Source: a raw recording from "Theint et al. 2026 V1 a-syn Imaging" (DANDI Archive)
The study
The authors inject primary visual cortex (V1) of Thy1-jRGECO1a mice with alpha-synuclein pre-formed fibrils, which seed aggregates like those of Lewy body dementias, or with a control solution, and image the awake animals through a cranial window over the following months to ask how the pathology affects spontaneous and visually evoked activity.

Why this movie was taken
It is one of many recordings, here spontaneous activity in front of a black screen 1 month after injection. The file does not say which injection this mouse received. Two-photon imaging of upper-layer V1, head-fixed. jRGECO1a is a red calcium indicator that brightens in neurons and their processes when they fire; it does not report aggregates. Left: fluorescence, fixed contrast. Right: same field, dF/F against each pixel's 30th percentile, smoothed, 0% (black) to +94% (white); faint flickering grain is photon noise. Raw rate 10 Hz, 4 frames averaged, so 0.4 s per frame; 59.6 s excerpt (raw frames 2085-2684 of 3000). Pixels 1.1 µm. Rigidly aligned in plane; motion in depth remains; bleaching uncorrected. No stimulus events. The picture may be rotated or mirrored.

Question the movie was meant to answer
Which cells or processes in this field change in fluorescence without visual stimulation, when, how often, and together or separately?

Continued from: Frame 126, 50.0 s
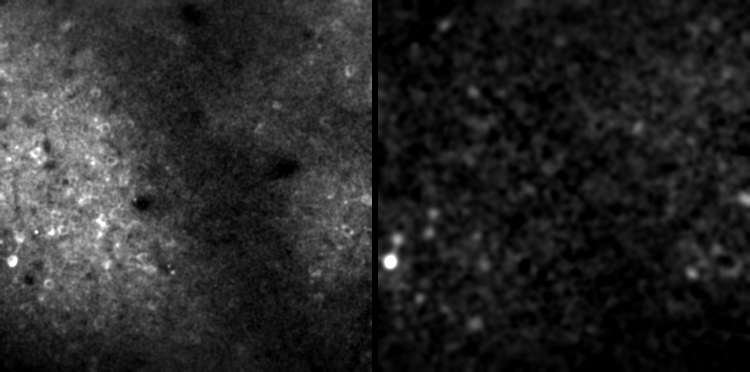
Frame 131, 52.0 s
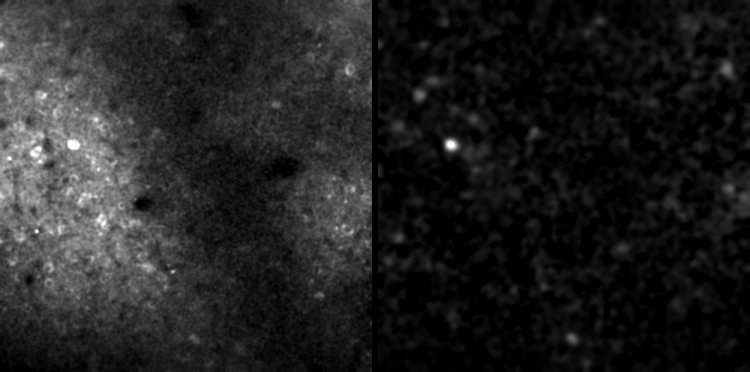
The burst at the near edge was sustained, and around it a loose local group formed and dispersed before another pyramidal cell fired. The edge soma dropped from about 125% at 50.0 s to about 75% and held there through 51.2 s before fading, so it kept spiking for more than a second. The cell just above it was up to 50.8 s, then faded. The persistent cell rose first, to about 50% at 50.4-50.8 s, and its upper partner followed, reaching about 55% at 51.2 s as the lower cell fell. 

The neuropil rose with them, by about 10% in the dense region and up to 17% beyond the dim band at 50.8 s, one of the broadest rises in the recording. Familiar rings kept their pattern from 50.4 to 51.6 s, so shared, perhaps arousal-linked input recruiting cells unevenly is a better explanation here than movement, although haze in the vessel gaps rose too and out-of-focus light contributes.

The far-edge cell filled the display at 50.8 s and then faded over about a second. Farther in, one soma beyond the dim band appeared at 50.4 and 51.2 s but not between, which two short bursts could produce.

By 51.6 s neuropil and most cells were falling. At 52.0 s an upper dense-region soma appears abruptly near the top of the scale. The familiar ring pair beside it remains in view, favouring a real burst.

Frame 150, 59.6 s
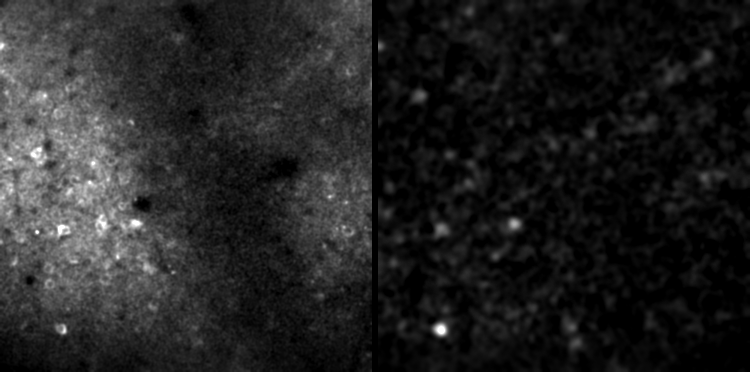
The network stays sparse to the end, with firing passing between small sets of pyramidal cells. The 52.0 s upper dense-region burst faded in place and was gone by 53.2 s. At 54.0 s one lower dense-region cell burst alone, and at 54.4 and 54.8 s two cells beyond the dim band filled the display one after the other. At 57.2 s the lower dense-region cell was raised together with the soma touching it, a pair also active together at 14.8 s, so partly shared input is plausible. By 58.4 s activity had shifted to scattered cells on both sides of the dim band. Most had faded by 59.6 s, but the soma beside the round vessel dipped and rose again, staying above baseline for over a second, which favours repeated spiking. The soma near the lower edge, raised at 57.2 and 59.2 s, is now at more than twice its baseline; it also burst at 9.6, 20.8 and 40.0 s.

A far-corner soma burst at 53.2 s and again at 56.0-56.4 s, with a quiet gap between. It rose and faded over two or more frames each time, so separate bursts explain it without movement.

Overall, individual cells recur at irregular intervals, mostly separately, with occasional loose groups. Motion limits some claims about synchrony, and this recording alone cannot link the pattern to alpha-synuclein.

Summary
Layer 2/3 pyramidal cells form a recurrent network that fires without visual input, while inhibition keeps most cells quiet. Spiking admits calcium, which brightens jRGECO1a. In Thy1-jRGECO1a mice the signal halves within about 0.1-0.2 s [PMC6181368], so short bursts can last one frame here and longer plateaus mean continued spiking.

Throughout the movie, small, changing sets of cells burst, usually for one to a few frames. Two touching cells beside the small lower vessel gap were prominent. The upper one burst at the start, at 8.8-9.6, 38.8, 43.6-44.8 and 46.0 s. The lower one fired at 5.2 and 9.6 s, then became persistent: it was more than 20% above baseline in 48 of 53 frames from 22.4 to 43.2 s, with its strongest bursts near 23-25, 26-27, 30-31 and 37-38 s, and a moderate rise at 50.4-50.8 s.

Broader episodes occurred at 9.6, 17.2, 40.0, 43.6-45.2 and 50.0-51.6 s. Those at 17.2 and 43.6 s began with abrupt changes in the ring pattern, so brain movement inflates them; at 9.6 and 40.0 s, and during 50.4-51.6 s, the pattern stayed stable. The quietest moments were 6.8 and 49.2 s, with others near 20, 36, 42 and 58.8 s.

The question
The movie answers this partly. Individual somata clearly change without stimulation, mostly at different times and at irregular intervals. Several recur: the persistent cell, its partner (about five bursts), the near-edge soma (0.0, 7.2, 40.0 and 50.0 s), a lower-edge soma (9.6, 20.8, 40.0 and 59.6 s) and two far-edge cells (about eight each). Many others appeared once or twice.

Loose co-activation is best supported at 9.6 and 40.0 s, when five or more separated cells brightened in one frame without a change in the surrounding rings. Exact order within 0.4 s is unresolved. Neuropil rises and falls almost alike across the field, so shared input, movement in depth and small changes in light cannot be fully separated. No process showed travelling activity, and no effect of pathology can be judged.

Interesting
1. The persistent cell and its touching partner tended to peak in turn. The lower cell led at 37-39, 43.2-43.6 and 50.4-51.2 s, but the upper led at 8.8-9.6 s, and each also burst alone; over the whole movie their signals are almost uncorrelated (r = -0.1). Both rings are visible together, so these are two cells, perhaps with partly shared input. A fixed one-way connection is not supported. Confidence is low with so few instances. Faster volumetric imaging, cross-correlation over the full recording and paired patching or single-cell optogenetics could test it.

2. One cell was active far longer than the others followed. It may be an unusually excitable but normal cell, or an early hyperexcitable one: raised spontaneous activity was reported in layer 2/3 of somatosensory cortex nine months after fibril seeding [PMC8643497], but this movie is at one month and the injection is unknown. I am confident of the repeated firing. However, its active period ends close to the depth shift at 43.6 s, so a favourable plane may have made it look more dominant. It could be tracked over sessions in both injection groups, then stained for phosphorylated alpha-synuclein.

3. Near-silent pauses separated active periods while rings and vessel gaps stayed visible, as at 6.8 and 49.2 s. They may reflect withdrawal of shared excitatory drive as arousal changes. Confidence is moderate for the pauses and low for their cause. Pupil, running and local field potential recordings, alongside a calcium-insensitive label to measure movement and light changes, could test this.

